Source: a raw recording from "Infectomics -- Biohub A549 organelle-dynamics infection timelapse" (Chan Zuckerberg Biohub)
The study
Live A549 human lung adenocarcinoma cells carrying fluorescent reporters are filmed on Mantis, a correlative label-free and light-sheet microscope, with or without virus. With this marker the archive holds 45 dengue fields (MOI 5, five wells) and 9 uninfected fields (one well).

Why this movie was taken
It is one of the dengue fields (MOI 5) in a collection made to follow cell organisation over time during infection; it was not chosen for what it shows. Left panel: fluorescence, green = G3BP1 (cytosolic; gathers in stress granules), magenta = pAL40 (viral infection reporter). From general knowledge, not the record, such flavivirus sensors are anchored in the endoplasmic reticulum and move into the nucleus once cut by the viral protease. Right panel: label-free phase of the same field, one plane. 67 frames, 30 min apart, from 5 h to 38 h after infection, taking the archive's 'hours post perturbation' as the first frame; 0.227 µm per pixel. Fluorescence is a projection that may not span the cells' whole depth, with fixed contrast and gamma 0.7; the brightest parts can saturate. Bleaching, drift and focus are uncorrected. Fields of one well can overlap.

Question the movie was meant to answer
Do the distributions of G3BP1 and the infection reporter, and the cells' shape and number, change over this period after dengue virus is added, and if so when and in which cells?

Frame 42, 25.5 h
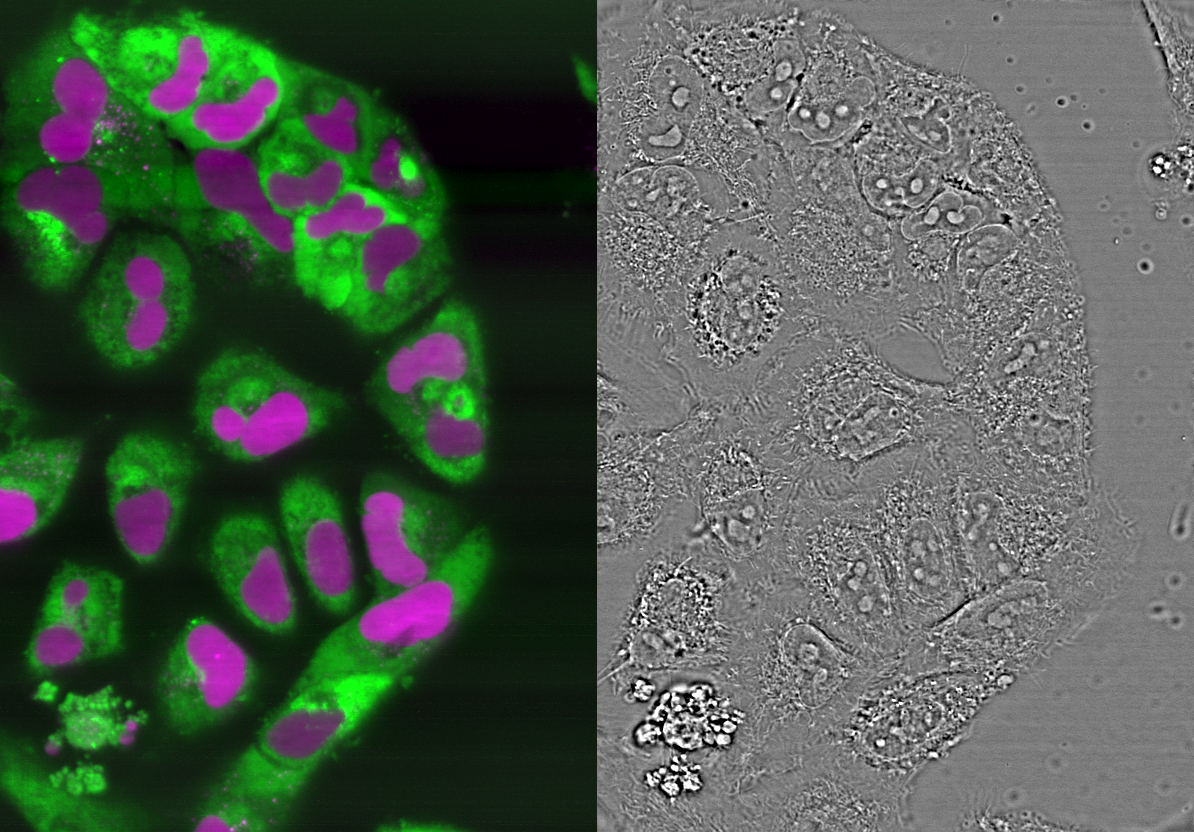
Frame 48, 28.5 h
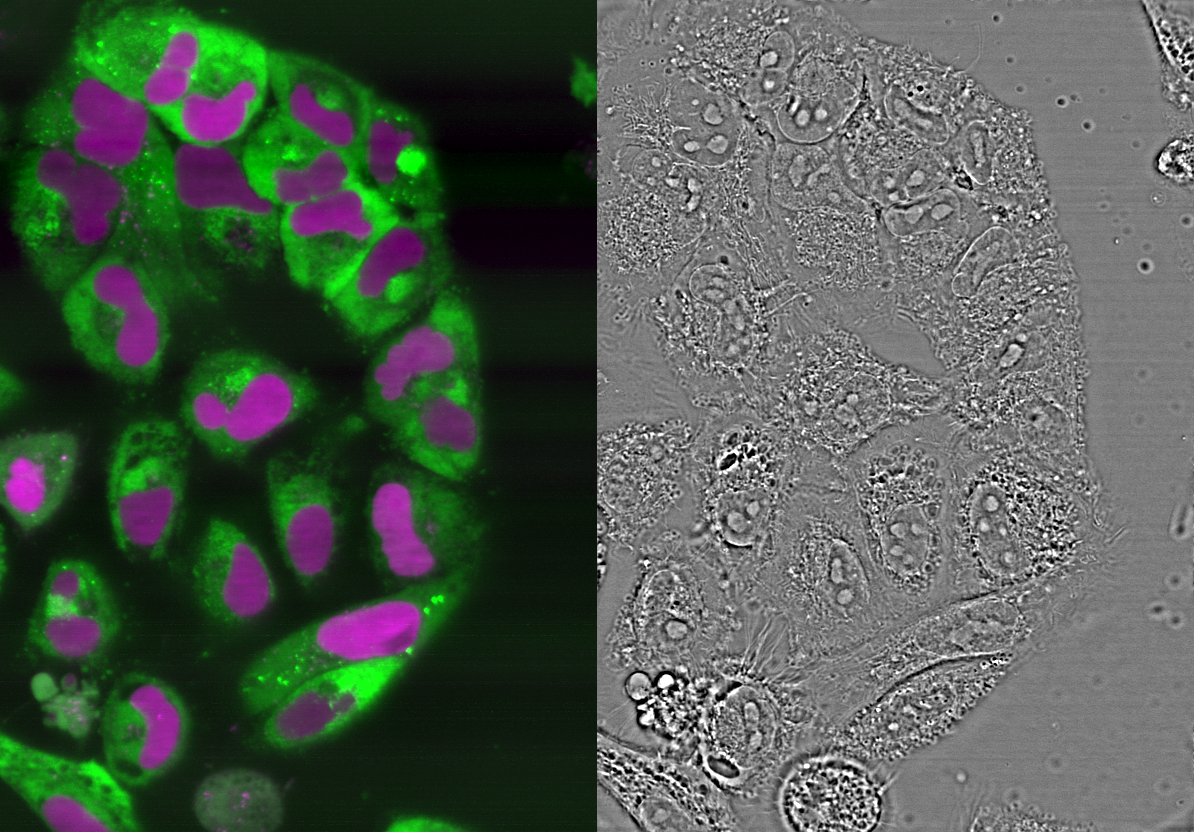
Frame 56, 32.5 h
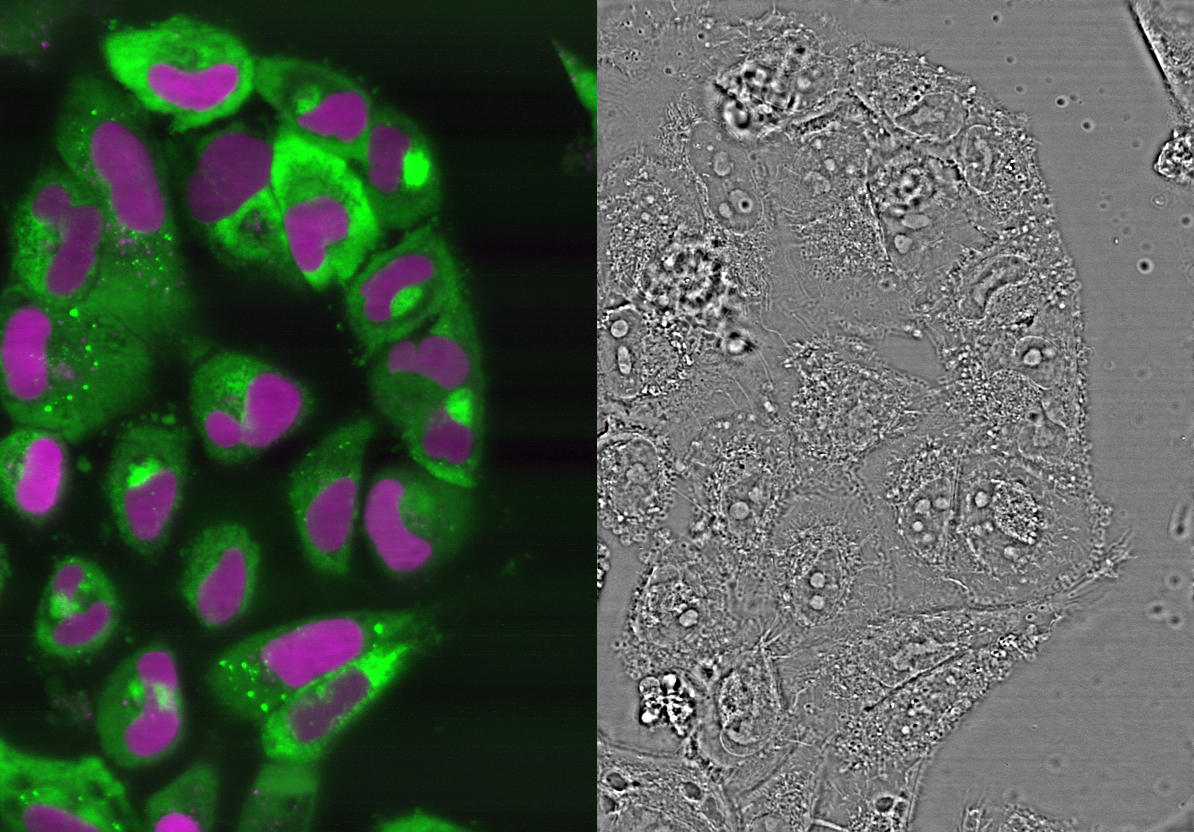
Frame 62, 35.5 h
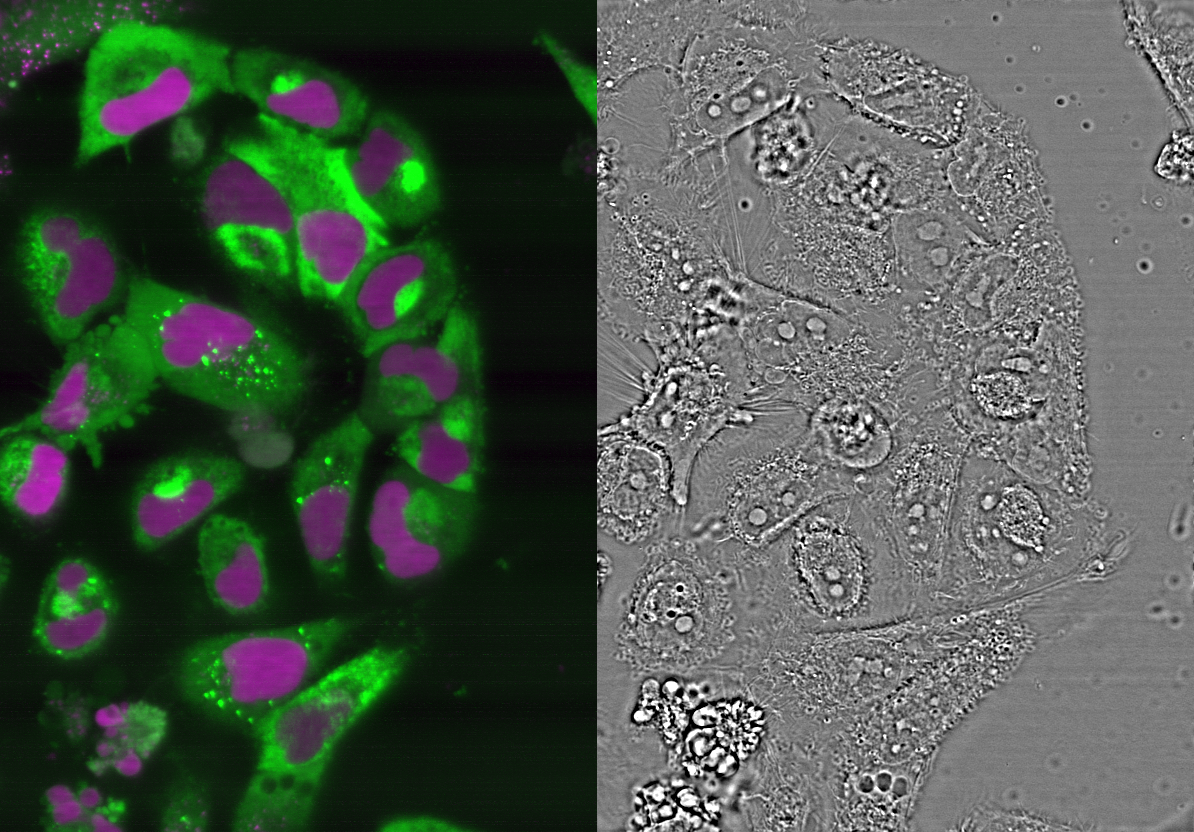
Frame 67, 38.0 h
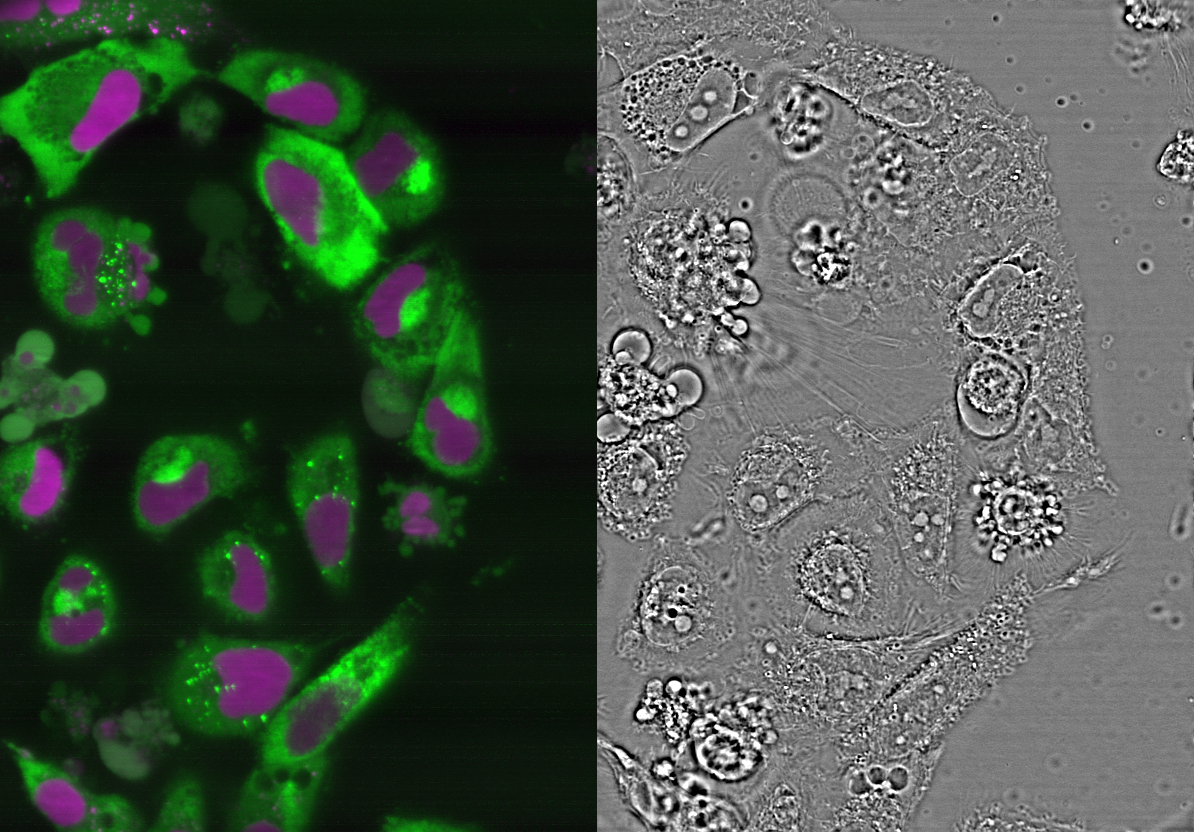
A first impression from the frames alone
G3BP1 builds a compact, irregular cap in the nuclear concavity, distinct from scattered round granules. Seen: in the left-of-centre cell G3BP1 is a diffuse juxtanuclear haze at 28.5-31 h, then a dense crescent on one face of the nucleus from about 33-34 h that lasts to 38 h while the surrounding cytoplasm dims. Several outer-chain cells show similar masses by 36-38 h. Other reporter-positive cells instead carry many small round granules, and the paired-lobe cell has both. Known: classical stress granules are usually scattered, dynamic droplets. Inference: the cap may be a second kind of assembly, with G3BP1 recruited to viral replication membranes, an aggresome-like site or the Golgi-centrosome region. The notes say the uninfected fields viewed lacked it.

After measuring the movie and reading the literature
Dengue-infected cells gather G3BP1 beside the nucleus
In 9 of 36 scored dengue-infected lung cells, and none of 19 uninfected ones, the stress-granule protein G3BP1 was gathered in one dense patch against the nucleus; in the one cell followed closely, small granules appeared and disappeared while the patch stayed.

What cannot be tested comes first: this dataset has no viral, ER, centrosomal or stress-granule marker beyond G3BP1, so what the patch is, and what causes it, is unknown.

G3BP1 normally fills the cytoplasm and condenses into small granules under stress. The reader's observation of a dense mass beside the nucleus is real. In the cell left of centre it starts as a faint brightening at 22.5-25 h, is a compact crescent by about 31-32.5 h (1-2 h earlier than reported) and lasts to 38 h. From 32 to 37.5 h it covers 22-34 um2 at 3.7-4.8 times the rest of the cytoplasm. Other cells in the outer chain show masses from 24.5-28.5 h, some as rings. The reported cytoplasmic dimming is weak.

Caps appear in 3 of 3 other dengue movies. In shuffled crops at 34 h, clear caps were in 9 of 36 infected and 0 of 19 uninfected cells, with possible ones in 6 and 1 more. Most infected cells therefore had no clear cap at that time. Blinding was imperfect, all uninfected cells are from one well, and two automated detectors failed to separate conditions.

In one outer-chain cell, seven granules appear at 34.5 h, four remain at 35 h and none at 35.5 h, while the cap is present in all 16 measured frames. This suggests two assemblies, but it is one cell and one pulse. The cap brightened during the pulse, the granules may have left the projected depth, and in B1 some caps seem to break up.

Thickness alone is unlikely: G3BP1 is 2.3-4.9 times higher in nine caps, the reporter 1.06-2.06 times. But that reporter signal is dim and above 1 in all nine, so thickness may contribute.

My leading inference, about even odds, is G3BP1 on the perinuclear viral replication compartment. Published work places dengue replication in perinuclear ER clusters (PMC10754076) and G3BP1 in Zika replication complexes (PMC6613768). Against it, the caps are smaller than those compartments, phase texture gives no support, and dengue work found G3BP1 with viral RNA in puncta (PMC4081823). An aggresome or centrosome-Golgi accumulation and coalesced granules remain open.

No paper accompanies the record. Flaviviral recruitment of G3BP1 is reviewed (PMC11962251), so this is a new case of a known kind. What I did not find in print is the live coexistence of both forms; an unopened 2015 paper on dengue G3BP1 granules in lung cells could narrow that further.

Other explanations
1) Aggresome-like or centrosome/Golgi-region accumulation, about 20-25%. For: nuclear concavity, ring with dark centre, late timing, many cells later die. Against: begins at 22-25 h in a cell alive 13 h later, which is weak. Needs gamma-tubulin, vimentin, GM130. Not excluded.
2) Coalesced stress granules or another RNA condensate, about 20%. For: G3BP1 is the marker; the cap brightened and enlarged slightly during the granule pulse; in B1 some caps seem to break up and cells in the same area later carry granules (identities not tracked), so caps are not always lasting. Against: one cap outlasted the pulse.
3) Thickness/projection as the whole explanation, about 5%; as a contribution, likely, since the reporter is also above 1 in all nine caps. Against as the whole: G3BP1 contrast 2.3-4.9, and no clear cap in 19 uninfected cells, some with indented nuclei (by eye).
4) Tag aggregation triggered by infection or dying; not testable here. Saturation: two of nine caps were 46-61% saturated (contrast a lower bound); the left cell had at most 2% of cytoplasm saturated. Bleaching cannot make a local increase.

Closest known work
Nearest opened: PMC6613768: Zika, Huh7, fixed at one day; G3BP1 diffuse in mock, strongly colocalised with dsRNA, partly with NS5 and with envelope, and in isolated replication complexes. Same: infection-driven G3BP1 relocalisation. Differs: Zika, another cell line, no time course. Left as new: a live time course in dengue-infected A549 and one cell with cap and transient granules together.
PMC10754076 (opened): live imaging of ER clustering into perinuclear compartments in Zika, dengue in a supplement. Differs: ER marker; the passages returned do not mention G3BP.
PMC4081823 (opened): dengue-2, Huh7; G3BP1 with viral RNA in cytoplasmic puncta (Fig S6 caption), slight stress-granule induction.
PMC11962251 (review, opened): flaviviruses recruit G3BP1 to replication sites; cites Xia et al. 2015, dengue induces G3BP1 granules in human lung epithelial cells. Xia was not opened and could show similar masses, so novelty is not secure.
PMC4054376 (TIA-1 at perinuclear tick-borne encephalitis virus replication sites): not available, title only.
PMC12282152 (arterivirus recruits G3BP1 to replication sites): abstract only.

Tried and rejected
Results that did not support the claim: an isolated-blob detector scored uninfected movies too (2-15 per frame against 2-23 in dengue), and a per-nucleus score passed roughly half of uninfected objects (for example 14/25 and 14/20 at 35 h, against 8/10 to 17/19 in dengue) and most dengue objects already at 6.5 h. By overlay both pick up gaps, edges, nucleoli and bright neighbours, so I judged them invalid; there is therefore no working automated measure of cap frequency. First trackings failed (a check wrong seed; a check background included, cells swapped). Shuffled scoring was chosen after these and is only partly blind: I had seen the movies, nuclei were found by reporter in infected and as dark holes in uninfected movies, and 11 of 66 crops were dropped before unblinding (4 infected, 7 uninfected). The reader's mother/sister link was not checked.
PROJECTION AND EXCERPTING: the projection could exaggerate cap contrast, merge small granules into a mass, overlay structures at different depths, or lose granules that move out of range; it does not easily explain the infected-only pattern. Frames are 30 min apart, so pulse lengths are coarse.

